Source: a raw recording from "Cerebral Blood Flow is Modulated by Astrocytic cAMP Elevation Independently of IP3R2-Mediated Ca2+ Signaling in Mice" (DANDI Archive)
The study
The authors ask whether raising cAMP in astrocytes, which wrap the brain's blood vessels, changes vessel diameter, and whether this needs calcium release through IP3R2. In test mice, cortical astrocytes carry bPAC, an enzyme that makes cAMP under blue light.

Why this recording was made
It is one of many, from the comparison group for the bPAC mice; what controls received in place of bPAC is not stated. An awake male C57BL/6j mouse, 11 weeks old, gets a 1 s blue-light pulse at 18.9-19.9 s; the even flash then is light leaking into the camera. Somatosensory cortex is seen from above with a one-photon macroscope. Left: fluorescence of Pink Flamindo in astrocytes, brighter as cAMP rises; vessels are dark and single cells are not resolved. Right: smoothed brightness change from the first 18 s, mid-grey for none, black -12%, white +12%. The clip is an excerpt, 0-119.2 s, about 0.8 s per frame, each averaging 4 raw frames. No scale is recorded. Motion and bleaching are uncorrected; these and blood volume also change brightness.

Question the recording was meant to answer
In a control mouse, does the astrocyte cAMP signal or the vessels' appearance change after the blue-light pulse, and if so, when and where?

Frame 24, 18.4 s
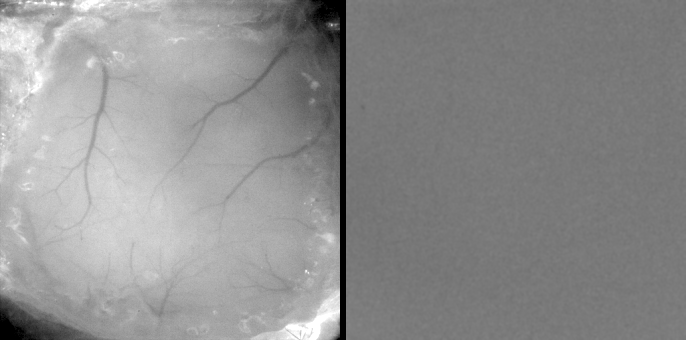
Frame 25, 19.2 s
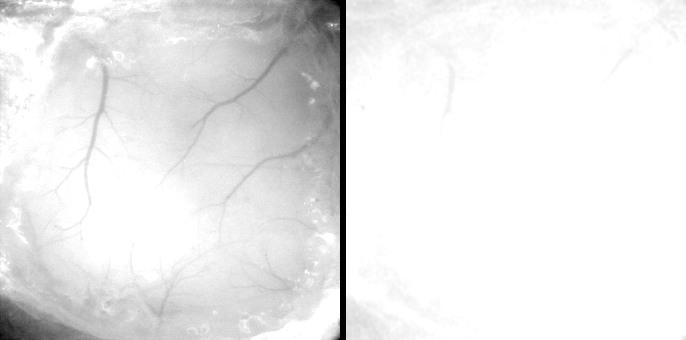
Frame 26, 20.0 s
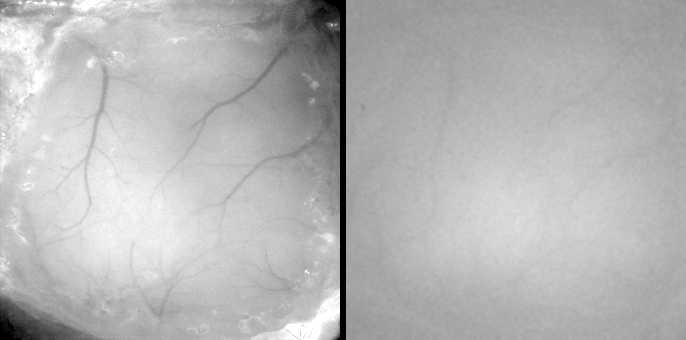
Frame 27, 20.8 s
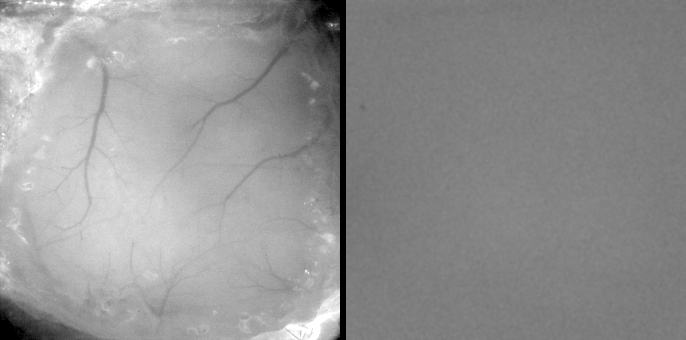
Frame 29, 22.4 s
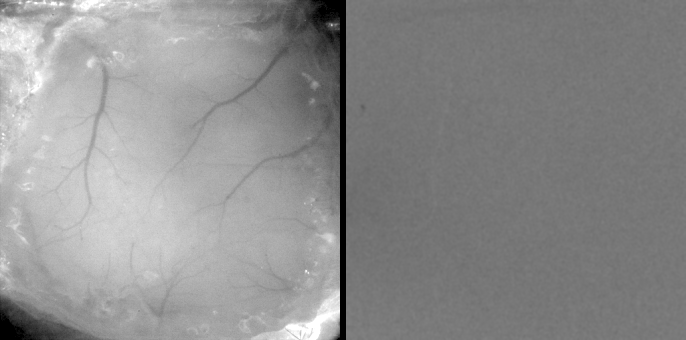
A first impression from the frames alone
Brief light-shaped afterglow in the tissue, probably blue-light activation of Pink Flamindo itself. At 20.0 s the tissue keeps more of its flash (about 37-41%) than the non-brain margins (about 28-30%), and at 20.8 s the centre is still about 0.5% above baseline although the light is off and the margins have recovered. The excess is strongest where the light was strongest and is gone within about 2 s. Astrocytes would probably not make and clear cAMP that fast in so regular a pattern. The related mApple-based sensor R-GECO1 is known to photoactivate with a sub-second half-life [PMC3586699], whereas blue light alone changed Pink Flamindo little in cultured cells [PMC5544736]. If real, the effect adds a false early cAMP component in every bPAC animal. A tiny true cAMP transient, or slow autofluorescence in the tissue, remains possible.

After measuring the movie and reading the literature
Cortex glows briefly after blue light ends
In a control mouse, red fluorescence from the cortex stays raised for about a second after a blue flash, in the shape of the light, probably because blue light briefly brightens the cAMP sensor itself rather than because cAMP rises.

The test that would name the cause, the same flash on cortex without sensor, cannot be run with these movies. What can be shown is an afterglow, established in one of three control mice.

In this recording the frame straddling the end of the pulse keeps more of the flash in some parts of cortex than others. In the next frame, light off, the centre is 0.8% above its level just before the pulse while bone is slightly below. That residual is only three null SDs, and one chance value was larger. A second recording of the same mouse, anaesthetised and lit for 3 s, is decisive: fluorescence climbs during the pulse and then falls 105, 35, 15 units at 0.8 s steps. Fitted independently, build-up and decay share a time constant of about 0.6-0.7 s. That recording predicts the map of the 1 s recording in 197 tiles, r 0.905 for the mixed frame and 0.92 for the dark one.

Evidence against must be stated. Of four other control movies, only that one shows the decay clearly. In 323 whole-field brightening swamps it and the prediction fails (r 0.19); in the two other mice the dark-frame residual is 1.7 and 1.1 null SD. The afterglow follows the blue light, not resting brightness (partial r -0.23), and vessel shadows are inconclusive. It is therefore not localised to astrocytes.

Could processing make it? Averaging four raw frames explains most of frame 26, but cannot carry light into frame 27, or into frames 29-31 of the 3 s movie. The smoothing and scaling of the right panel are not responsible, since the raw-scaled left panel was used; clipped tiles were excluded. Excerpting is irrelevant to a 2 s event. Video compression cannot be fully excluded without raw files, but would not give one decay law at two pulse lengths.

Camera lag fails because tiles with matched flash differ 2.4-fold in afterglow. True cAMP is unlikely, since the one bPAC movie takes tens of seconds to fall. The best explanation, about 70%, is photoactivation of Pink Flamindo, which is built on mApple. The mApple sensors R-GECO1 and, nearest, RdLight1 in mouse brain behave this way at similar speed. Slow luminescence of tissue or optics is the main rival.

The Pink Flamindo paper reports little response to blue laser alone in cells. I found no report of the effect for this sensor, but the source paper could not be opened. If right, the artefact affects only the pulse and the next 1-2 s; in the bPAC mouse the signal is about 14-15% at frame 27 and lasts.

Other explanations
1. Slow luminescence of tissue, cement, glass or filters excited by blue light (about 17%). For: no sensor-free control; afterglow tracks blue light better than resting brightness; patch at a similar camera position in several mice. Against: tiles with matched flash (540-640 units, n 58) differ 2.4-fold in afterglow, 34-83 units; kinetics match mApple sensors.
2. True cAMP in control astrocytes (about 5%). Against: gone in 1-2 s, whereas the one bPAC movie falls from about 16% to 7% over about 30 s (bleaching uncorrected); beam-shaped. What controls received is unstated.
3. Haemodynamics, movement, arousal (about 4%). Clearly present in 323, and probably in 331 and 338; flat in 322, where the afterglow is largest. Light-evoked vessel dilation in naive brain is known.
4. Camera lag or lamp tail (about 3%). Against: component/leak ratio varies 0.09-0.51, and matched-flash tiles differ.
5. Processing (about 1%): see full report.

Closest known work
Nearest: PMC11095934 (passages opened). Blue light alone evokes RdLight1 transients in mouse striatum, 4.5-7.0% dF/F, tau 0.42-0.52 s, growing with pulse duration and power. Same: mApple-based, in vivo, full-field light, sub-second decay. Differs: dopamine sensor, neurons, photometry, ms pulses. Left as new: a matching afterglow with Pink Flamindo in mouse cortex.
PMC3586699 (passages opened): R-GECO1, half-life 0.56/0.94 s, protein and worms; different sensor and tissue.
PMC5544736 (passages opened): Pink Flamindo paper; 488 nm laser alone 'induced little increase' in HeLa cells; Supplementary Fig. S7 not seen.
PMC11829771 (passages opened): Pink Flamindo in Dictyostelium with a -mPAC control; no photoactivation in the passages read.
PMC5789972, PMC13360413, PMC6981284 (passages opened): none found.
PMC5290324 (passages opened): blue light alone dilates vessels; a different effect.

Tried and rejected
Fixed-fraction camera lag or lamp tail: rejected. Bottom-left corner as leak reference: display-clipped. Centre frame-25 value: 80-100% clipped in the 325, 323 and 331 movies. Absolute frame-26 ratio as evidence: rejected, too sensitive to pulse end. 323 frame 27 as a clean repeat: rejected. Centre-minus-periphery dF in awake movies: too noisy (pre-pulse SD 0.26-0.48%). Vessel shadow: inconclusive. Dependence on resting brightness: came out against. My earlier 'clear in 3 of 4 other movies' is withdrawn. The first reader's 'every bPAC animal': not testable in the one opened; its response is about 14-15% at frame 27 and lasts, against about 0.7-1.4% afterglow in control 325.

